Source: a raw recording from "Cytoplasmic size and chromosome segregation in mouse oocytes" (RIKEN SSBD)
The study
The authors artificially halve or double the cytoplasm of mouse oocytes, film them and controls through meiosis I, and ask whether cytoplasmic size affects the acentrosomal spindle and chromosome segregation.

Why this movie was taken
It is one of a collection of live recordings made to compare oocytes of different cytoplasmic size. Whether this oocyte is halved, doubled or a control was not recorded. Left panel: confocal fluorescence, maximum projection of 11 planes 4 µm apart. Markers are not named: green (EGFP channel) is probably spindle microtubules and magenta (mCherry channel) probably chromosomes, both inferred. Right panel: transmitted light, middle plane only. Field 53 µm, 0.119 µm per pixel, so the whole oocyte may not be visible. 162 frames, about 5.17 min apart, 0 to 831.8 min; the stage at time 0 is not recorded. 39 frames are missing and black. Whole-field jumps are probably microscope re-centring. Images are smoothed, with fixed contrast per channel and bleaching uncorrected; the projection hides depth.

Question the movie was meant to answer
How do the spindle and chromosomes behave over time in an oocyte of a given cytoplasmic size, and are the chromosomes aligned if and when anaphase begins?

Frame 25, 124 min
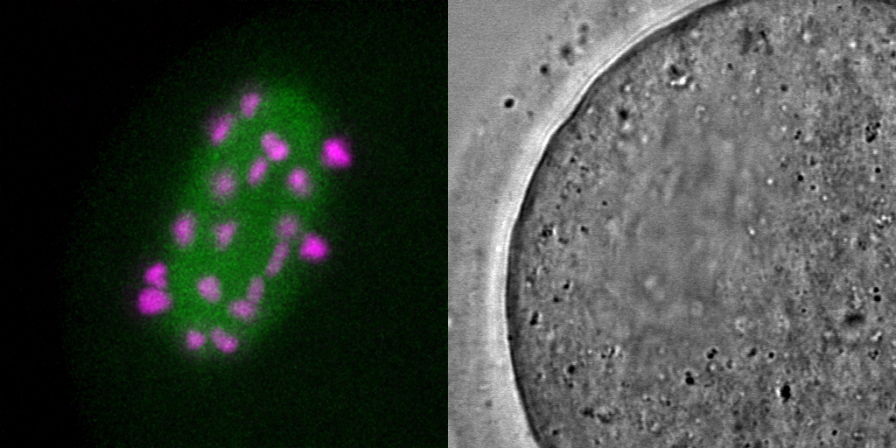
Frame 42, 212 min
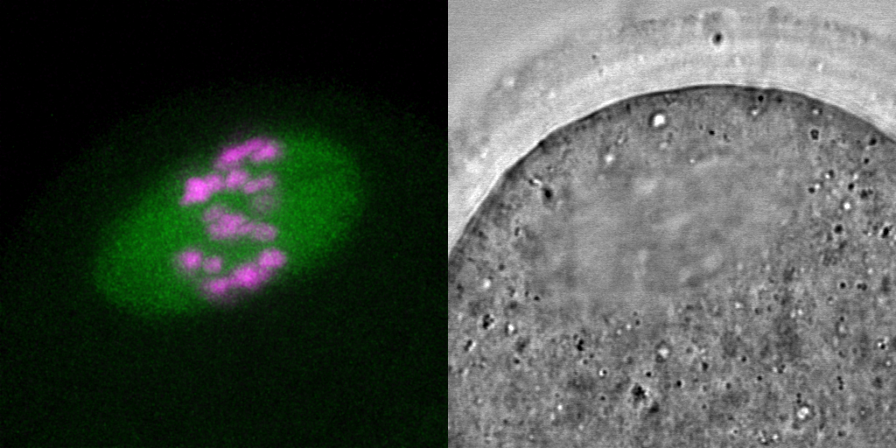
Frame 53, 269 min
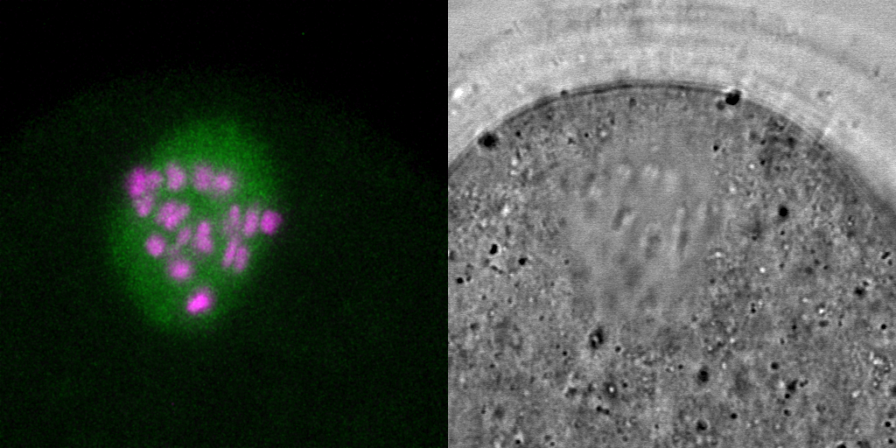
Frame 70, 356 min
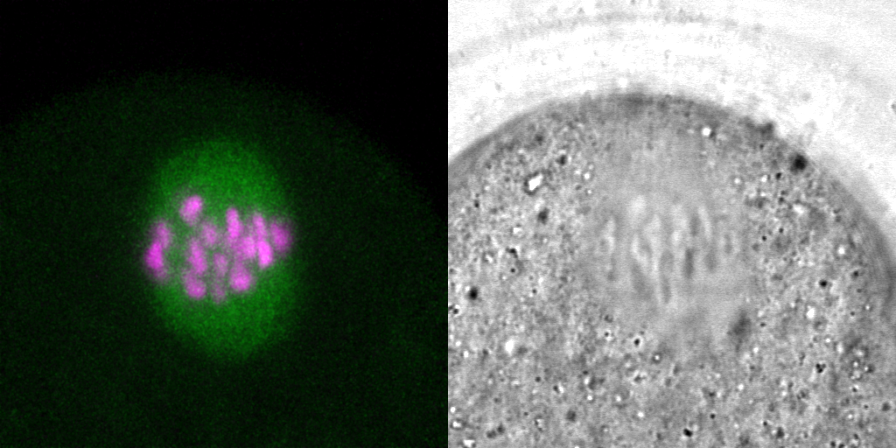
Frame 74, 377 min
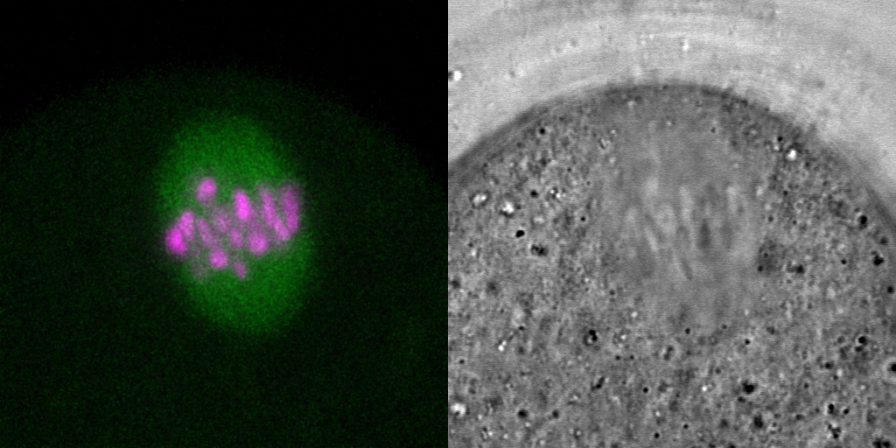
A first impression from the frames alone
Both meiotic spindles overshoot their length and then shorten as the chromosomes form a band. Seen: the first spindle reaches about 35 µm with scattered chromosomes. It stays near 34 µm while most congress, then drops to about 26 µm between 212 and 238 min as the band narrows. The second reaches about 29 µm at 610-620 min, again with chromosomes along its whole length, then falls to about 23 µm by 641 min and about 20 µm by 692 min. Each loses roughly a quarter to a third of its length. Inference: bi-oriented kinetochores pulling poles inward, or a shift from kinesin-5 sliding toward inward force or depolymerisation at the poles, could set the final length after chromosomes attach. In meiosis I shortening lags most congression, so attachment maturation may matter more than chromosome position.

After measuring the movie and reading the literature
Egg spindle overshoots, then shortens after chromosomes line up
In two of four filmed mouse oocytes, including this one, the first division spindle grew to about 33-35 µm with chromosomes spread along it and then became at least a fifth shorter, partly or mostly after the chromosomes had gathered in a band; what causes this was not tested.

What would settle the cause cannot be tested here: there is no 3D pole distance, no kinetochore marker and no record of the cell's condition. A rough substitute, chromosome length along the spindle, did not rise as the spindle shortened, which speaks against the first reader's idea of growing pull. Cause is therefore open.

What is seen is clear. A mouse oocyte builds its first meiotic spindle without centrosomes, and here it first grows too long: about 34-36 µm at 150 min, while the chromosomes lie along its whole length. They gather by 176 min, the spindle stays long for another 35-40 min, then loses about a quarter of its length between 212 and 238 min.

The images are projections, so tilt could mimic shortening, and it does in L6. A tilted plate looks broad; here it became narrower as the spindle shortened. That limits true length to about 27-28 µm, against at least 34.7 at the peak, so at least 20 % is real. This assumes a disc-like plate. The check is imperfect: among 13 end-on frames of L6 it flagged only six, and in several later frames of this movie the limit is loose. Three thresholds agree, and spindle brightness did not drop during the fall, so smoothing, threshold and bleaching are poor explanations.

The behaviour is shown in two of four cells. L28 falls from about 33 to at most 24 µm, part of it after its chromosomes had formed a band. L24 and L6 are undecided once tilt is allowed for.

The second spindle shortens too in the one testable cell, becoming fatter at roughly constant volume. Its longest frames are cut by the image edge, and tilt weakens the evidence. I first contrasted this with volume loss in meiosis I, but L28 has the same volume at its longest and shortest, so I do not claim a general difference.

Over-elongation before stable attachment, then restraint, remains my leading inference (about 45 %). Against it are the absent rise in chromosome stretch and, in this cell, falling volume and green signal, which suit depolymerisation at the poles (about 35 %). Turning towards the cortex coincides here, but L28 shortens deep in the cytoplasm.

The nearest paper opened is PMC5797964: extra HSET gives 36 µm spindles with chromosomes from pole to pole that later shorten. PMC12214816 says attachments prevent excessive elongation. What may be new is the same sequence without a reported motor perturbation, in two cells. The source paper and Courtois 2021 could not be read and may already show it.

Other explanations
1. Pole-end depolymerisation or changed sliding balance, independent of attachment (about 35 %). For: area, volume and summed green fall together in L3; HSET-lengthened spindles also shorten by NEBD+7h (PMC5797964). Against: in L28 volume is the same at peak and end (2.8 and 2.8, width 12.8 to 15.8), although it falls from 3.6 after band formation. 
2. Spindle turning or cortex contact (about 10 %). For: in L3 pole-cortex distances change from 10.4 and 7.8 µm (212 min) to 22.2 and 5.2 (253) during shortening. Against: L28 shortens with its centre 24-27 µm from the cortex. 
3. Pure tilt (about 7 %). A projection can produce apparent shortening, as in L6. Argued against in L3 and L28 by the narrow plate, but the bound assumes a disc and its control is partial. 
4. Bleaching, smoothing or threshold (under 3 %): three spindle thresholds agree and spindle brightness does not drop during the fast fall. 
5. Manipulated cell size or exogenous microtubule marker as the reason for the long phase: cannot be excluded; marker and condition unrecorded. Estimated diameters (about 68 µm L3, 66-72 L6, 52-55 L24, about 60 L28; one outlying fit each in L24 and L28) do not order peak lengths.

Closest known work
Nearest opened: PMC5797964. With HSET overexpression, spindles average 36 µm at NEBD+1h30, chromosomes lie pole to pole, and spindles shorten to control size by NEBD+7h. Same form; differs in being induced, and its controls are described as gathering chromosomes in a belt before elongation. 
PMC12214816 (opened by keyword): NDC80-9D gives an excessively elongated spindle; late attachments said to prevent excessive elongation. It plots 3D aspect ratio over time (plots not seen). No passage found on shortening of an unperturbed spindle. 
Courtois et al. 2021, EMBO Rep, PMC8024892: tried, not open; known from title and citation only; may contain this time course. 
PMC12457643 (by keyword): aspect ratio rises in controls, volume plotted over time; no shortening in passages read. 
PMC7253481 (by keyword): Ndc80 needed for bipolarity in meiosis I, not II. 
PMC7125192 (by keyword): 29.27 µm control length at 7 h. 
PMC4728387 (by keyword): fixed MI spindle 33.3 µm. 
PMC5171862 (by keyword): KIF2A in oocytes, spindle length only cited for mitosis. 
Left as possibly new: the overshoot, pole-to-pole scatter and shortening in 2 of 4 cells with no HSET perturbation reported in the record.

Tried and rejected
A contrast of meiosis I (volume loss at constant width) with meiosis II (reshaping at constant volume): dropped as a general claim, because L28 meiosis I has equal volume at peak and end, and meiosis II is one cell with edge-cut peak frames. The meiosis II bound at 641 min: dropped, mask touches the edge. L24 as a repeat: downgraded by frame medians. Shortening with rising bivalent stretch: not found. Projected length alone: tilt mimics shortening in L6. Cortical contact: fails in L28. Scaling with cell diameter: no order in four cells. 'Shortening always follows congression': undecided in L28, where early length and spread fall in proportion, as tilt would also give. The drop during anaphase I is the threshold following the bright midzone.

